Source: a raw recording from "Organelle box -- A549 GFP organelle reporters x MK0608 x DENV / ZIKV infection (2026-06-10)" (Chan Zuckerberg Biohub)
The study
Live A549 human lung adenocarcinoma cells carrying one GFP organelle marker and one mCherry virus reporter are filmed with or without dengue or Zika virus, in MK-0608 (30 uM; an inhibitor of viral genome replication) or DMSO vehicle.

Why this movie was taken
It is one of 16 fields listed for Zika virus plus MK-0608 with this marker (well D4), in a collection that also has Zika plus DMSO and uninfected cells with either treatment. Fields of one well may overlap and are not independent replicates. Top left: GFP-SEC61B (endoplasmic reticulum), maximum projection that may not span the whole cell depth. Top right: label-free phase, one plane. Bottom left: mCherry pAL17, a ZIKV translocation sensor; from general knowledge, not the record, such sensors are ER-anchored and move to the nucleus once cut by viral protease. Bottom right: merge, GFP green, mCherry magenta. Spinning-disk confocal, 0.352 µm per pixel, gamma 0.7, fixed contrast; bright parts can saturate. Four frames at 0, 6, 12 and 18 h after the first; filming began a few hours after virus addition, dose not given. Events between frames are unseen; bleaching, drift and focus are uncorrected.

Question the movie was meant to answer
In virus-exposed cells given MK-0608, do the sensor's location, the ER marker or the cells' appearance change over 18 h, and how does this compare with the other conditions?

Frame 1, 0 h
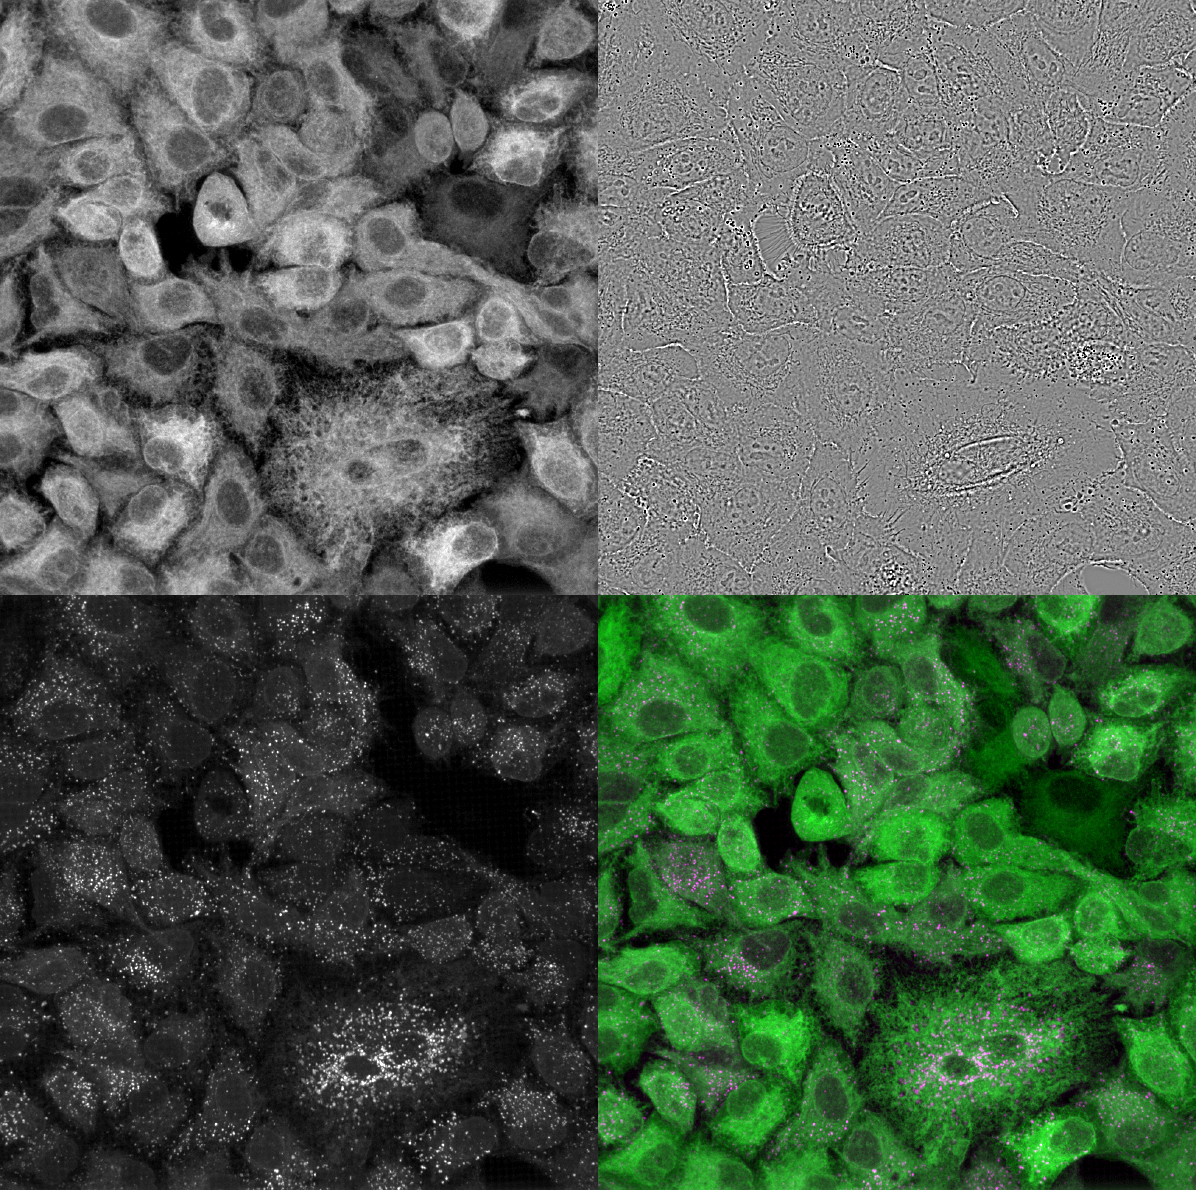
These A549 cells form a nearly confluent sheet, and their endoplasmic reticulum (ER) is the membrane Zika virus would use. GFP-SEC61B, a translocon subunit, marks that membrane. Incoming Zika RNA is translated there, the NS2B-NS3 protease helps cut the polyprotein, and the polymerase then copies the genome in ER-derived compartments. MK-0608, a nucleoside analogue, should stop the copying but not the first round of translation, so any protease should stay scarce. The sensor asks whether enough accumulates to cut it and send mCherry into nuclei.

At this first time point, the ER looks ordinary: SEC61B fills the cytoplasm, outlines the nuclear envelopes and leaves most nuclei dark. One very large, flat cell with two apparent nuclei spreads its ER thinly enough to resolve the network. No cell shows an obvious dense ER mass beside its nucleus, as reported in advanced flavivirus infection.

The sensor is mostly in cytoplasmic puncta over a faint haze, with no strong nuclear accumulation. The puncta do not resemble the ER network; they are probably mCherry in lysosomes or aggregates. Expression varies, and a few cells have almost none, so they cannot report infection. Absent translocation this early fits drug action, but equally early or absent infection.

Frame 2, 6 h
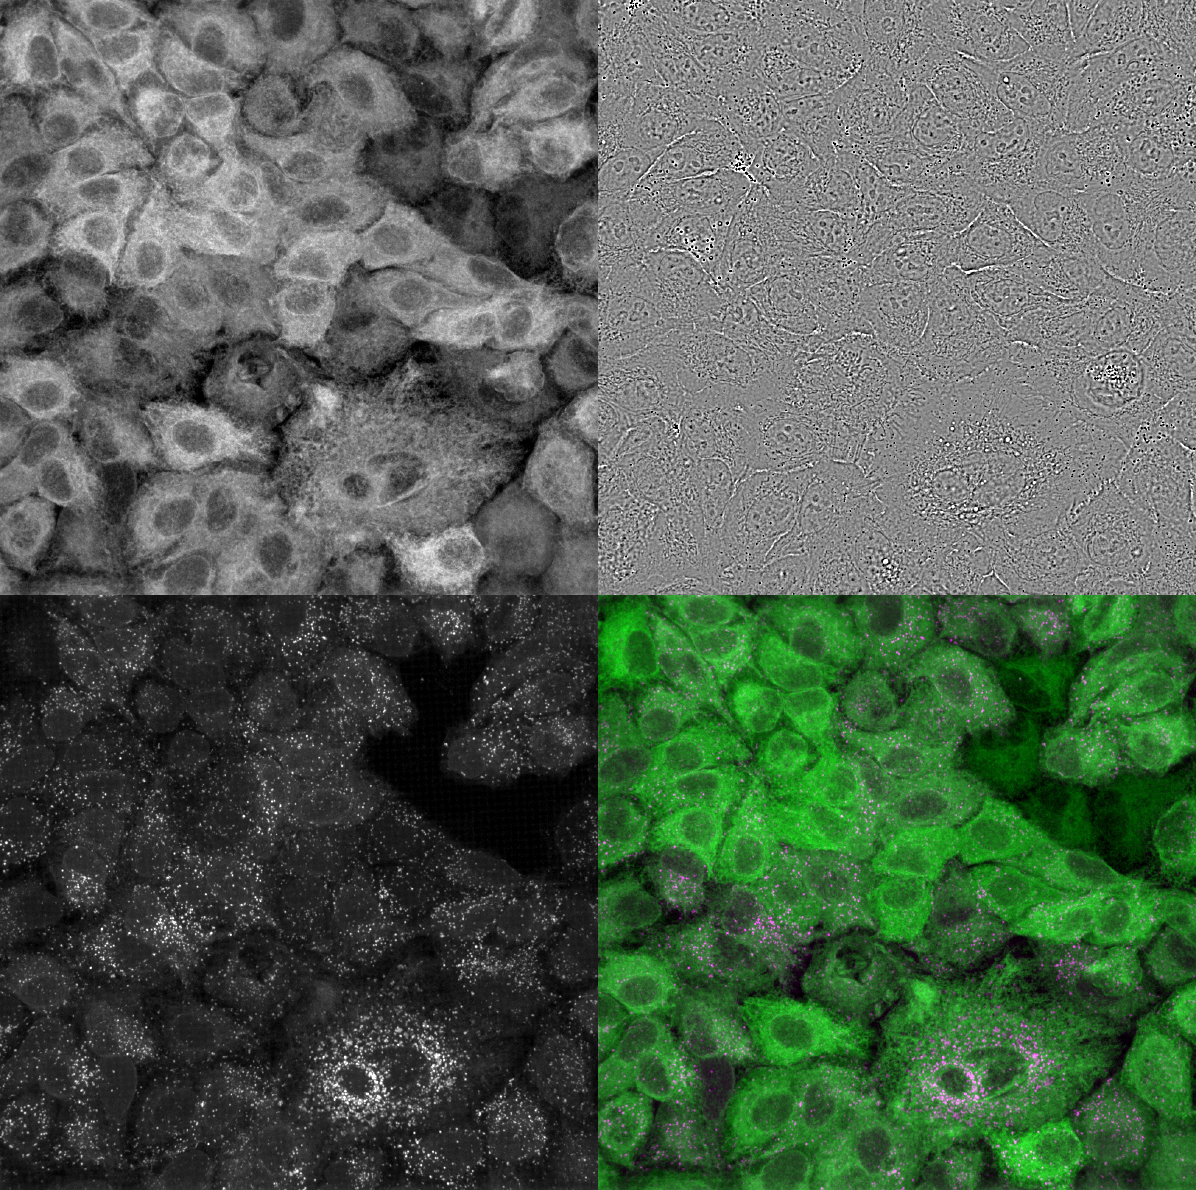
The sheet has kept moving and spreading, with no sign that the sensor has been cut. Nuclei stay no brighter than the faint cytoplasmic haze, and mCherry remains in puncta. In the giant cell the puncta already lay around both nuclei; their ring about the smaller one has only tightened slightly, as lysosomes would if carried inward along microtubules, though their identity is still a guess. At this cell's margin a small thick knot of ER has appeared, with smooth sensor haze over it, probably a locally folded or thickened edge.

Cells have closed the bare gap in the upper part of the sheet, so the culture remains motile. The ER still fills cytoplasm and rims nuclei, without a clear, widespread juxtanuclear mass. One cell beside the giant cell has a dark, folded centre, and a rounded, granular cell lies nearby; these could be vacuolation, engulfment or dying cells, and neither is specific to Zika.

The empty nuclei fit MK-0608 holding protease back. In two Zika plus DMSO fields several nuclei (5 and 8) have already filled by this time, so enough time has passed for cleavage without the drug. Fewer infected cells in this field could still contribute. The patch of nearly sensor-free cells remains uninformative.

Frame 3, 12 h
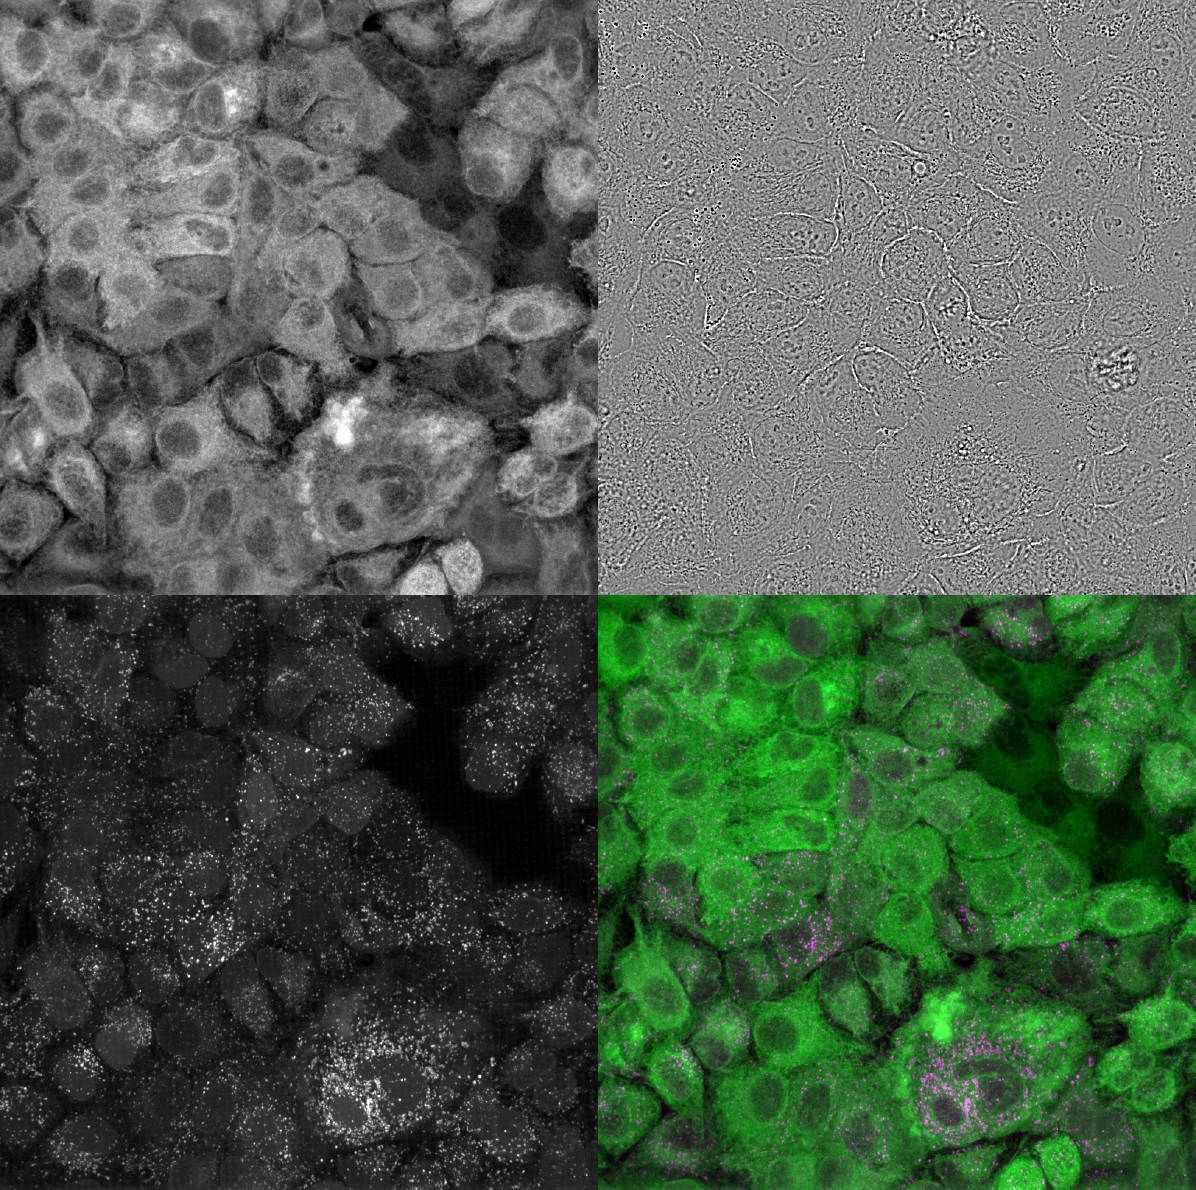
The sensor is probably starting to be released in a few cells. Several nuclei are now smoothly brighter than the cytoplasm around them, about 1.6 to 2.6 times in the five clearest, whereas neighbours stay level with theirs. The giant cell's nuclei are also brighter, by roughly half since 6 h, while the SEC61B signal over them has fallen, so a thicker layer of ER is a poor explanation. Uninfected fields, with or without MK-0608, show no such filling at this time, which favours limited viral protease activity; most sensor is still in puncta. In the upper sheet a compact ER mass now sits against one of these nuclei, a possible early replication site, though stress or rounding could look alike.

The giant cell is pulling in its thin margin. Its lacy ER has become denser, and SEC61B is brightest at the cell edge, where smooth sensor haze lies too. Retraction piling up membrane in a thick or folded border probably explains this better than a viral mass. The puncta around its smaller nucleus have loosened.

The single ER-rich cell beneath it is now a rounded pair, and two smaller cells stand where the cell with the folded centre was; division is likely for the first and possible for the second, but mitosis was not caught. The rounded, granular cell has shrunk into clumps and lost bright SEC61B, which favours death of unknown cause.

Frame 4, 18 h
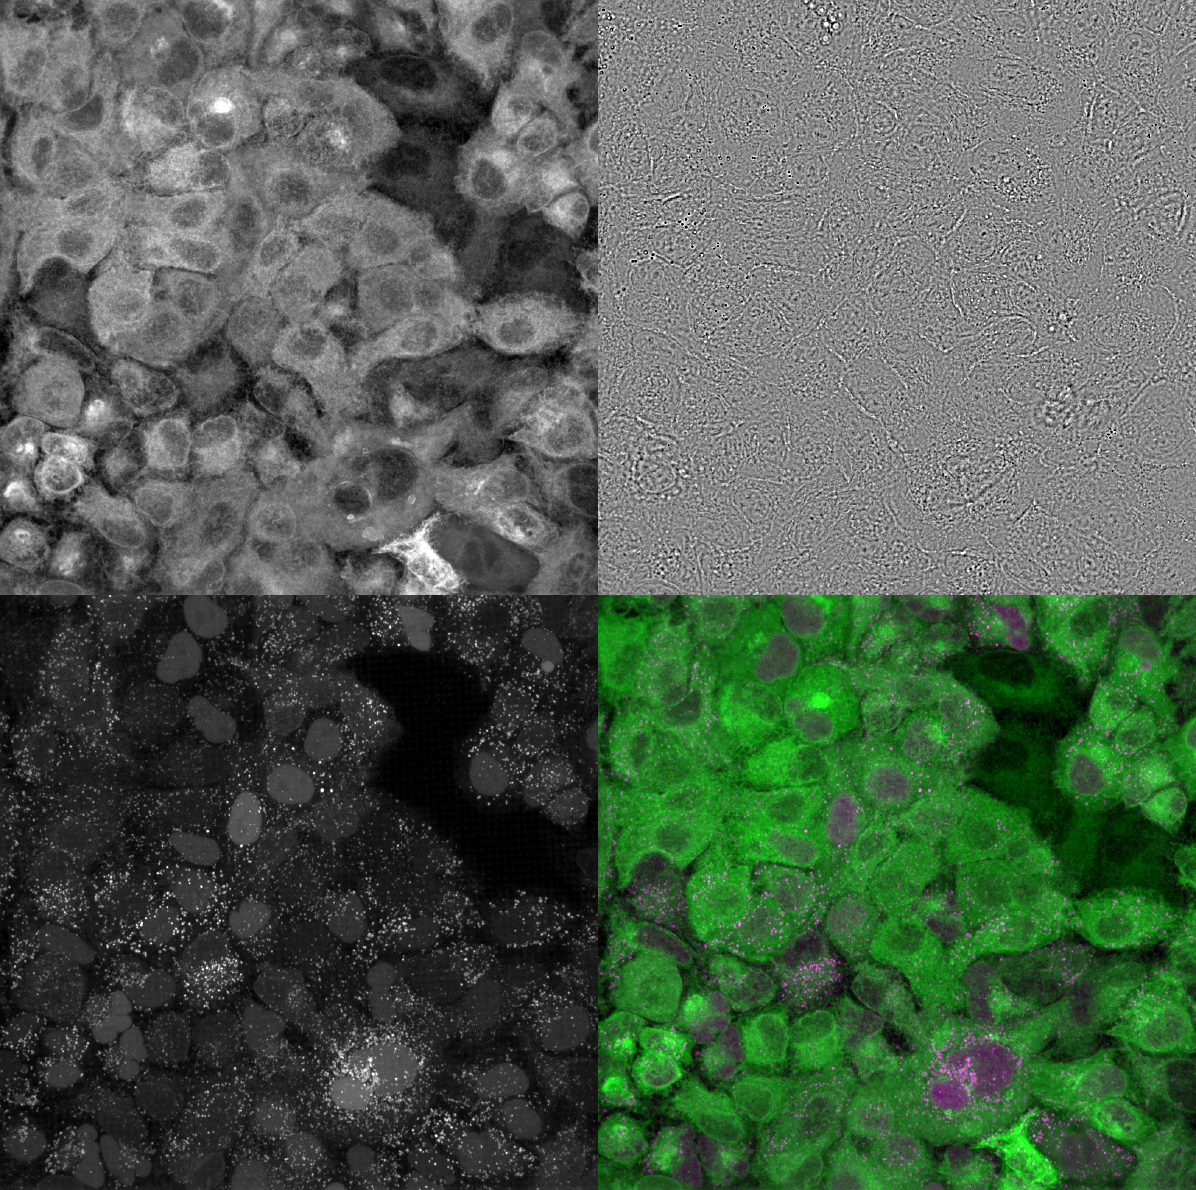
Sensor mCherry has now entered nuclei in many cells, the clearest change so far. At least 13 nuclei are smoothly filled, typically two to five times brighter than their cytoplasm. The giant cell's two nuclei, faintly raised at 12 h, have each roughly doubled, so the earlier signal was probably the start of this. Viral protease cutting the ER-anchored sensor is the best explanation: uninfected cells show no comparable filling at this time, with MK-0608 or with DMSO, so neither the drug nor time in culture releases mCherry. MK-0608 has therefore not kept protease negligible; replication may be incompletely blocked, or translation of incoming RNA may suffice. It has probably held cleavage back, since Zika plus DMSO fields had more filled nuclei by 12 h (28 in each of two fields) and now have brighter ones.

Signal varies between cells, as uneven infection or sensor expression would produce, and puncta persist. One upper cell has a compact SEC61B mass against a filled nucleus, and several lower-left cells have filled nuclei that are lobed or curved around dense ER. Similar pairs are common in Zika plus DMSO, and Zika replication membranes gather on one side of the nucleus in A549 cells [PMC13288479], so virus-remodelled ER is plausible, though rounding or stress remains possible.

The giant cell's bright ER border has dispersed, so its pile-up was transient. Where the rounded pair stood, a stretched cell now has the densest ER in view, perhaps one of the pair respreading. The nearly sensor-free cells remain uninformative.

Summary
Zika RNA is translated at the ER, where NS2B-NS3 protease helps process the polyprotein and could cut an ER-anchored sensor, freeing mCherry for nuclei. MK-0608 should block genome copying, limiting new viral RNA and protease, but not the first translation.

At 0 h, these A549 cells had SEC61B throughout the cytoplasm and around nuclei, with sensor mainly in puncta and faint haze. By 6 h, the sheet had closed its bare gap; nuclei remained unfilled. By 12 h, the giant binucleate cell had drawn in its margin, one neighbour had been replaced by a rounded pair (probably division), a granular cell had apparently died, and a few nuclei, including the giant cell's two, had brightened slightly.

By 18 h, mCherry clearly filled at least 13 nuclei. Some of these were lobed or curved around compact ER masses, but most cells kept ordinary ER. Viral protease is the best explanation, because uninfected cells show no such filling at 12 or 18 h.

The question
Largely answered for the sensor. Nuclei are unfilled at 0 and 6 h, faintly raised in a few cells at 12 h and clearly filled in many at 18 h. A second field of this well behaves alike (1, 4 and 15 filled nuclei at 6, 12 and 18 h). One uninfected field with MK-0608 and one with DMSO have none at 12 or 18 h. Two Zika plus DMSO fields have 8 and 5 at 6 h, 28 each at 12 h, and 33 and 30 at 18 h, with stronger contrast against the cytoplasm.

MK-0608 therefore appears to delay and weaken relocation, by roughly six hours or more, without preventing it. Incomplete block is plausible: this nucleoside stops flaviviruses by half at about 5 to 15 µM in other cell assays [PMC4862633], not far below 30 µM. The ER follows the same order: compact masses and lobed nuclei are widespread in Zika plus DMSO but local and late here. Each condition rests on one well in this comparison, with one or two fields viewed, so the size of the drug effect is uncertain, and no stain shows which cells are infected. Cells move, round and occasionally die, without sheet-wide destruction.

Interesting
1. The giant cell's two nuclei brighten together, by about half between 6 and 12 h and twofold more by 18 h. Free mCherry may enter both from shared cytoplasm; joint filling is clear, the mechanism only probable. Frequent imaging with a cleavage-resistant sensor, then NS3 staining, would test it.

2. One upper cell has a compact SEC61B mass beside an mCherry-filled nucleus at 18 h; a cell in about the same place, among similarly arranged neighbours, had bright juxtanuclear ER and a faintly raised nucleus at 12 h. Lower-left cells pair dense ER with lobed, filled nuclei, as many Zika plus DMSO cells do. Flaviviruses concentrate ER in perinuclear replication compartments [PMC10754076], so a viral cause is likelier than not, but stress or rounding remains possible and uninfected cells occasionally show bright ER patches. Double-stranded RNA and NS3 staining, or correlative electron microscopy, would help.

3. The nearly sensor-free cells stay grouped for 18 h and are also dim for SEC61B. They may be a clone with weak or silenced transgenes. Uninfected fields also hold sensor-poor cells, so infection is not needed to explain them. The pattern is clear, shared ancestry only plausible. Lineage tracking and transgene measurements would test this; viral RNA staining would show whether they are infected unseen.

